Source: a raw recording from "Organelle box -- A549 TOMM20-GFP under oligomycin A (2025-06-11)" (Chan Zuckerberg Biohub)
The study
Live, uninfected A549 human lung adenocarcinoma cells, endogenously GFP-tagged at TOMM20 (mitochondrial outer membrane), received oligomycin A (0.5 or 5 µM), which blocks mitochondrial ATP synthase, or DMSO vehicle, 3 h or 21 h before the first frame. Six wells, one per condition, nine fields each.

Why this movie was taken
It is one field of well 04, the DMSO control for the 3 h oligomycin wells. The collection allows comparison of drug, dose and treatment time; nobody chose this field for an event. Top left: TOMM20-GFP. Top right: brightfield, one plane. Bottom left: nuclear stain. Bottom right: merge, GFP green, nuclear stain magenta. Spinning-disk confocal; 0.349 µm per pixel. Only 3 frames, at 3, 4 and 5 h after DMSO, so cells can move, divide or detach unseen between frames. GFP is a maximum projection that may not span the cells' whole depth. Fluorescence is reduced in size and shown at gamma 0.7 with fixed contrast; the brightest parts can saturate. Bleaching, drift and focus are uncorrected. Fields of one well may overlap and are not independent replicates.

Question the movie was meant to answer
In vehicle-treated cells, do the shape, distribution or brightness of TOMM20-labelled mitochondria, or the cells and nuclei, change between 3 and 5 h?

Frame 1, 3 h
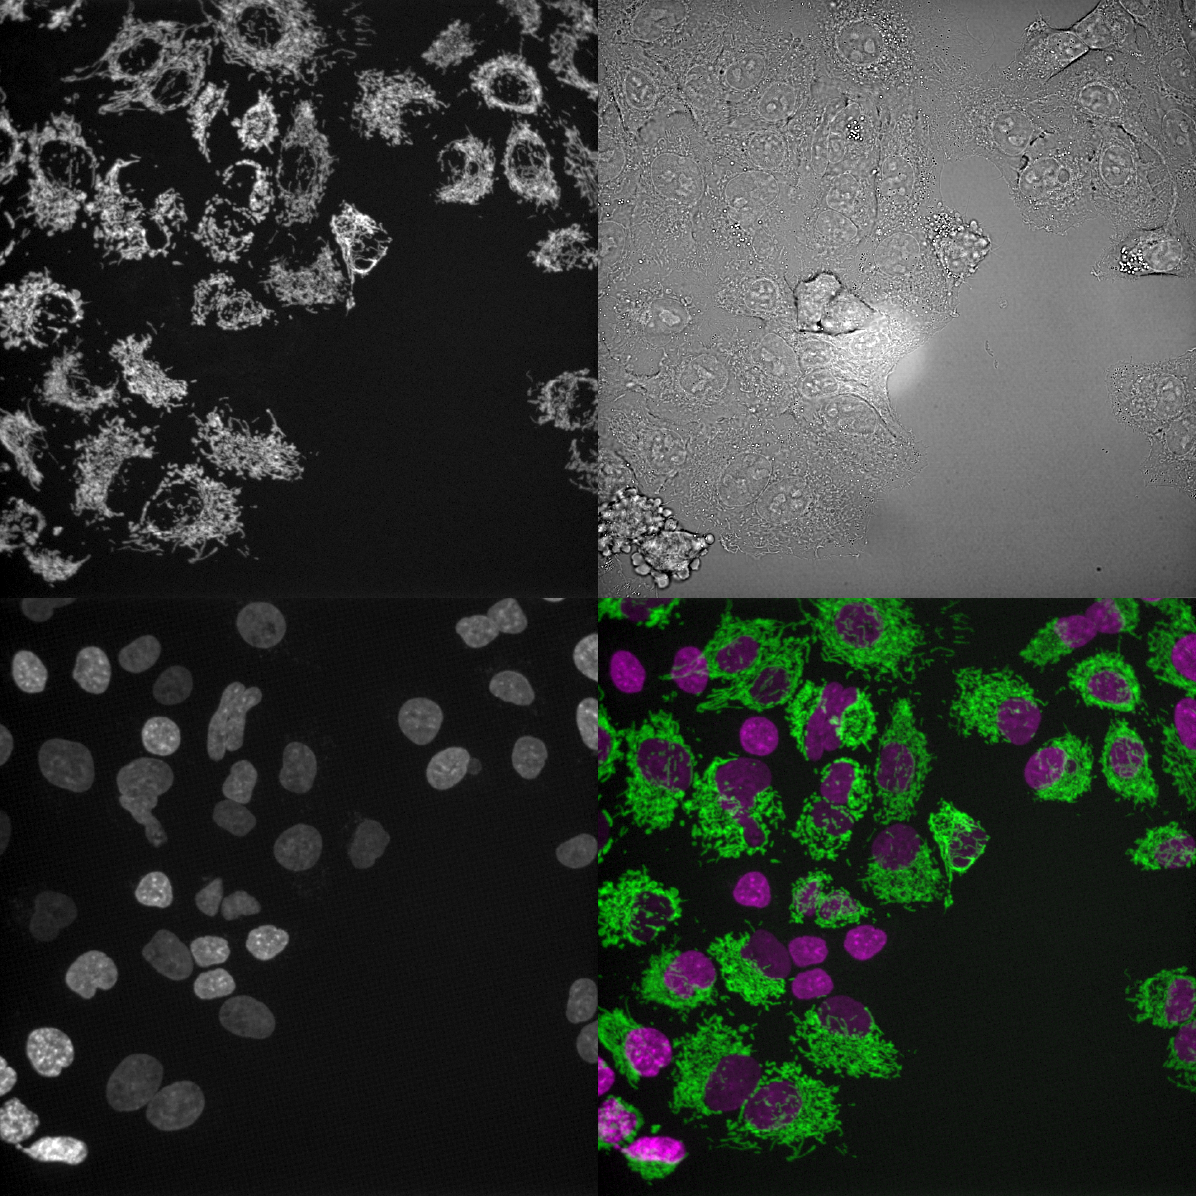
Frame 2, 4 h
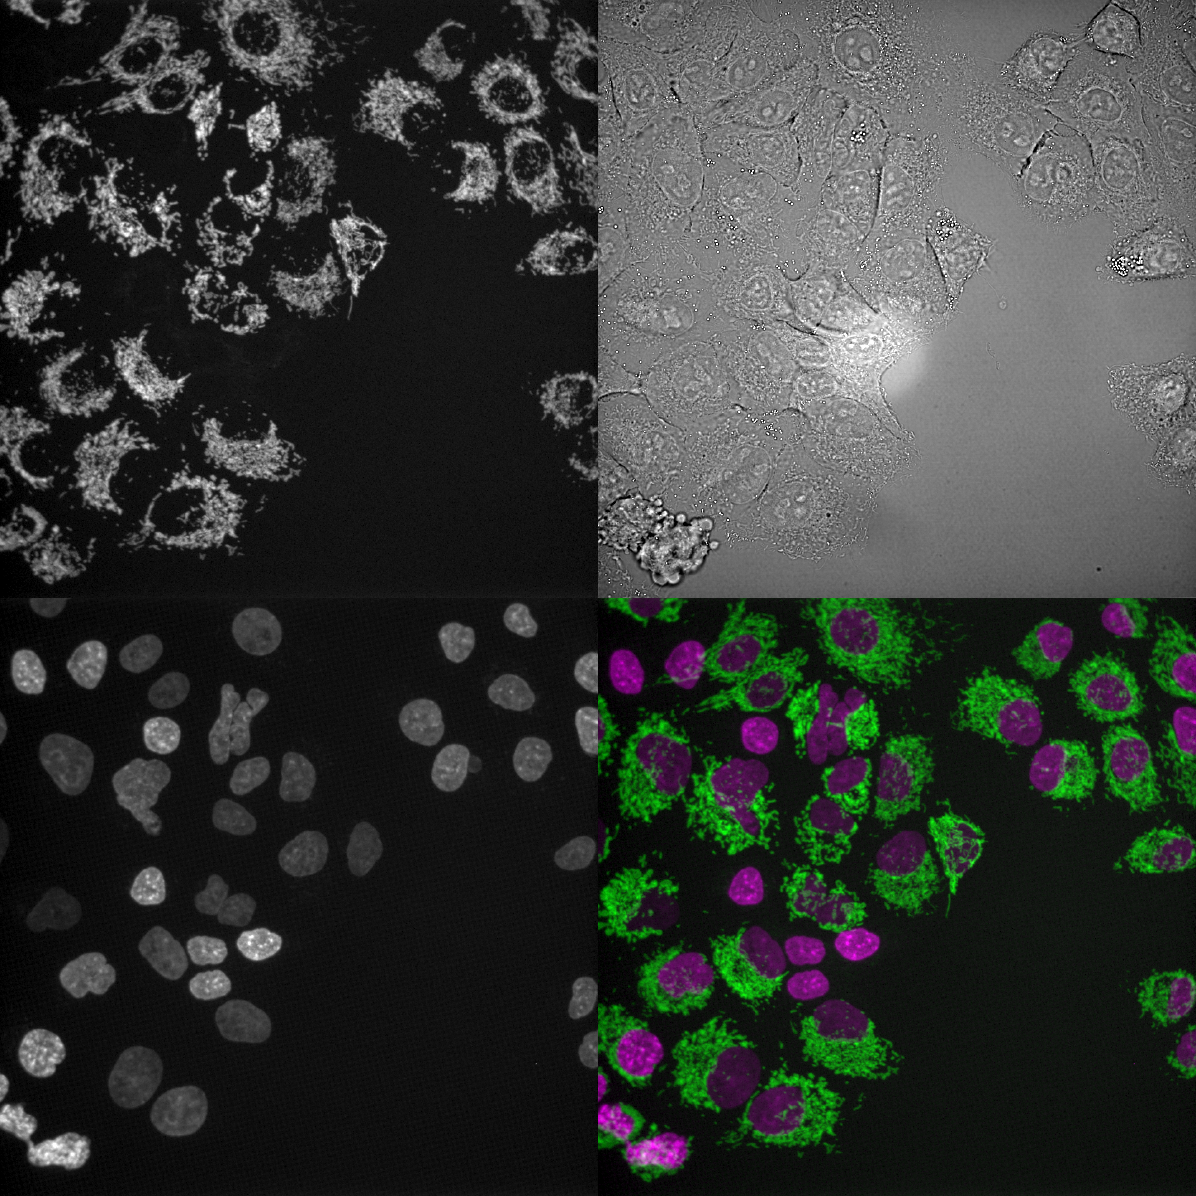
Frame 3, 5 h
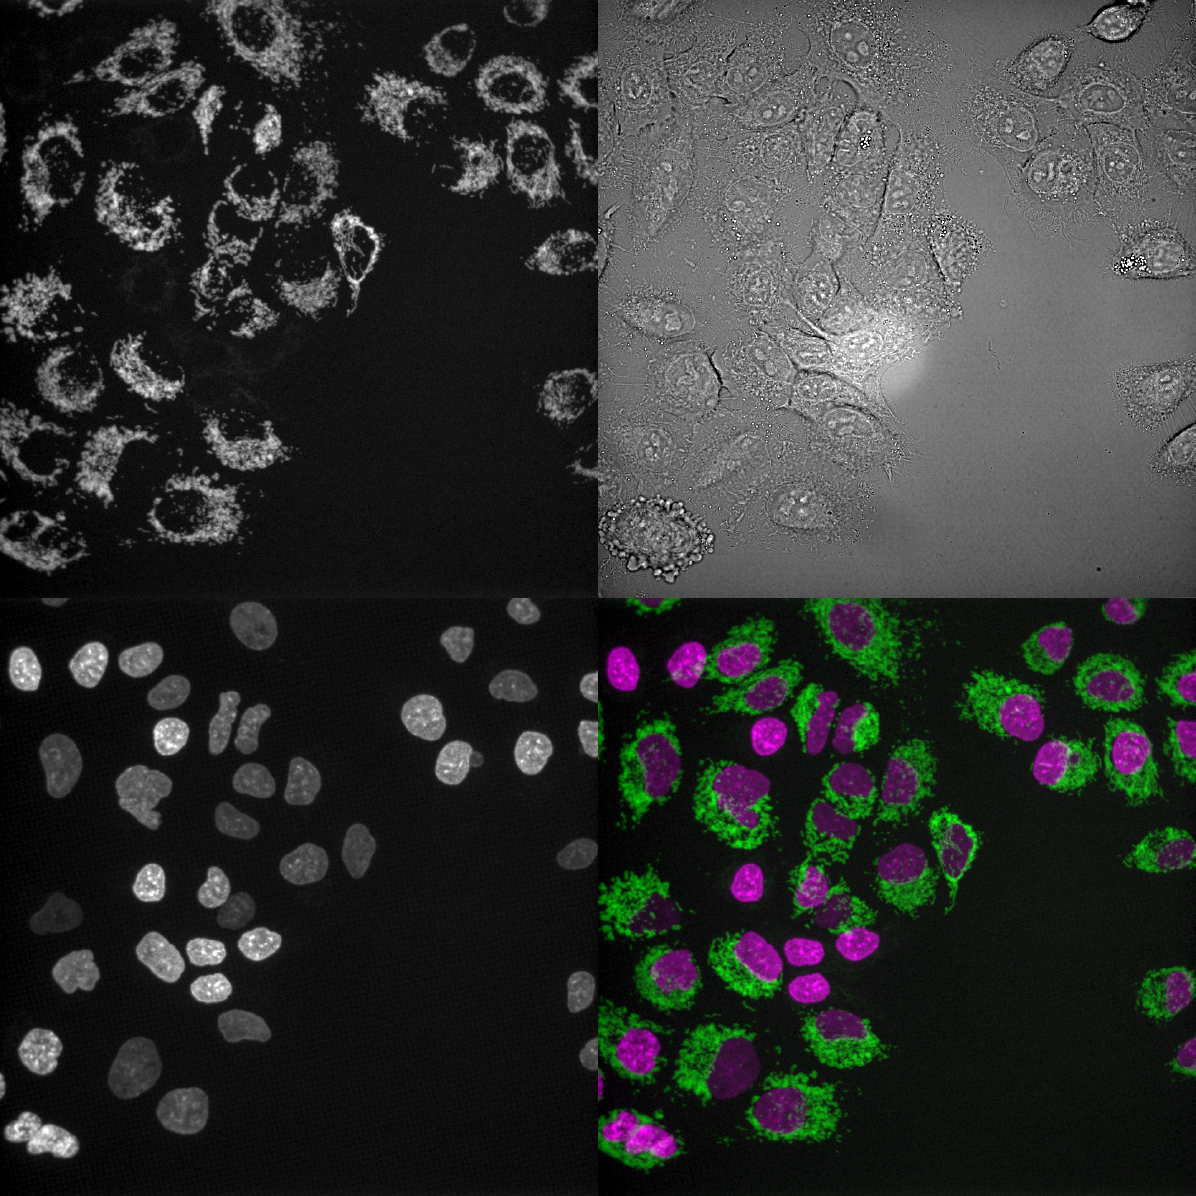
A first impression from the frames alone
Individual nuclei jump in nuclear stain while a sibling or other neighbours stay dim. Seen: between 4 and 5 h, one presumed daughter nucleus brightens strongly (almost threefold in the notes) and its sibling does not. A second nucleus nearby, in a well-spread TOMM20-positive cell against the GFP-poor cluster, is dim at 3 and 4 h and clearly bright at 5 h without shrinking. Other nuclei stay dim throughout. Beneath the general rise, this looks more like cell-by-cell switching than uniform dye loading. Known: A549 cells export Hoechst-type dyes through ABCG2, and DNA replication can at most double DNA content. Inference: cells may lose efflux or gain permeability at different moments, and siblings may diverge soon after division. Two of the clearest jumps are close together, which hints at local coupling, but the number is too small to establish it.

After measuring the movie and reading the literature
Nuclear dye loads suddenly, one cell at a time
In one vehicle-treated field, 6 of 31 tracked lung-cancer nuclei took up much more dye signal within an hour while neighbours, including one probable sister, did not; the cause was not tested, though cells failing to pump dye out is a likely one.

What is untested comes first: no inhibitor, histone reference, permeability dye, dark control or z-stack exists here, and the record does not name the dye. Cause is therefore inference.

What is seen is solid. In the main vehicle field, 6 of 31 nuclei gained more than 1.74-fold signal from 4 to 5 h, against 0 of 32 the hour before. Two small adjoining nuclei, presumed daughters from a compact respreading pair, matched at 3 and 4 h; then one rose 3.7-fold and the other 1.05-fold. A spread TOMM20-positive neighbour rose 2.9-fold without shrinking. Replication cannot do this, and a focus or exposure change would have to act on one of two touching nuclei. Shape does matter somewhat: both daughters dimmed by a quarter while respreading, and jumpers' texture sharpened.

Four of five other movies repeat it; in all six, 47 of 162 nuclei jumped from 4 to 5 h and 10 of 177 from 3 to 4 h, the latter all in one field. The 5 µM oligomycin field had none of 27 and none of 22, but started bright, near the level where jumpers end. That fits early failure of ATP-driven export; 0.5 µM did not start bright, and one field per dose is not a dose test.

Loss of dye exclusion at different moments, perhaps hastened by imaging stress, explains most of this. The evidence for stress is mixed. Jumpers lost more GFP and gained brightfield contrast in 3 of 6 comparisons; the other 3, including the main movie, were null. In one crop, about 3 of 5 cells that were bright but spread at 4 h had retracted by 5 h, yet dim cells retracted too, so brightening is not shown to be a warning.

The first reader's 'switching' is too strong. Main-movie jump sizes do not favour two components, intermediate rises are common, and hourly excerpting could turn a smooth rise into a jump. Sister divergence rests on one presumed pair; three of four adjacent pairs also split in another field, but none of seven pair-intervals did elsewhere, and kinship is unknown. Local coupling is not supported in the main movie; clustering elsewhere also appears in a field without jumps.

The nearest paper I opened, PMC5113006, reports ABCG2-dependent Hoechst heterogeneity in A549 with both states re-emerging from clones; PMC3206937 links ATP loss to lost Hoechst exclusion. What is left as new is only live tracking of asynchronous rises. The practical lesson for these fields is that nuclear-stain brightness should not be read as DNA content. Minute-scale imaging with Ko143, a histone reporter and reduced violet light would decide.

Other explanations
Smooth dye accumulation made to look abrupt by hourly sampling and unequal uptake/efflux: about 30%. FOR: intermediate rises and general upward shift, main jump sizes not two-component. AGAINST: some nuclei stay flat or fall beside jumpers. The deciding test, minute-scale sampling, cannot be run.
Unprovoked switching in healthy cells, sisters diverging: about 15% (counted above). FOR: the pair (n=1); main jumpers look ordinary. AGAINST: stress marks accompany jumps in 3 of 6 comparisons. Return from bright to dim was not systematically counted.
Focus, projection or condensation: about 7% as the main cause. FOR: sharper texture in jumpers; 25% shape-related change. AGAINST: two touching nuclei go opposite ways; area not reduced in main jumpers.
Swapped tracks: about 2%; shapes and positions match.
DNA replication: under 1%; at most x2 (established knowledge).
Local coupling: not shown in main (Moran I 0.15, p=0.20; within 80 px 0.20, p=0.07), other2 (p=0.66) or other4 4-5 h (p=0.34). Intensity change is clustered in other4 3-4 h (p<0.001), other9 (p=0.001) and other8 (p=0.004), but also in other5 (p=0.001), which has no jumps, so clustering is not specific to jumps (uncorrected). Shared clone or surroundings would suffice.

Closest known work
Nearest: PMC5113006 (opened in passages): A549, Hoechst 33342, ABCG2-dependent side population about 18-20%, both states re-emerging from single-cell clones, single-cell kinetic model. Same: cell line, dye class, retention heterogeneity. Differs: flow-cytometry snapshots and simulation. Left as new: only the live tracking of asynchronous rises, and one presumed sister pair.
PMC3206937 (opened in passages): glycolysis inhibitor lowers ATP and abolishes Hoechst exclusion. Same proposed mechanism; other cells, drug and population readout.
PMC2247179 (opened in passages): Hoechst uptake kinetics as a drug-resistance readout in lung-cancer lines; flow cytometry.
PMC11468280 (opened in passages): Hoechst live imaging, toxicity and possible phototoxicity; no jump in passages read.
PMC3599614 (opened in passages): Hoechst time-lapse 6 h in neurons, tolerated; no jump in passages read.
Ten searches found no tracked asynchronous jump; weak evidence of absence.

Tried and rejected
Saturation: key jumpers unsaturated. Display: gamma inverted; fixed contrast. Exposure change: neighbours in the same frame stay flat. Field position: rho -0.16 to 0.26. Starting brightness: main rho -0.06, p=0.77, inconsistent across movies (other4 -0.77, other9 0.60). Local GFP: main rho -0.02, p=0.93, though GFP-poor cells start brighter (rho -0.66). Integrated rise correlates with area rise in main (rho 0.73), partly the fixed threshold. Edge-gradient fell in jumpers but is confounded by that threshold.
Projection: GFP is a maximum projection; how the nuclear panel was made from the 3D stack is not stated, so 'integrated' is not total dye. Resizing, 8-bit gamma and video compression cannot make one of two touching nuclei triple. Projection could add a modest height or focus effect. Hourly excerpting can make a smooth rise look like a jump, and this is not excluded.
Not run: threshold sensitivity, systematic bright-to-dim count, blinded retraction scoring (call budget). Tracking is incomplete where cells retract (other4, other5 at 5 h).

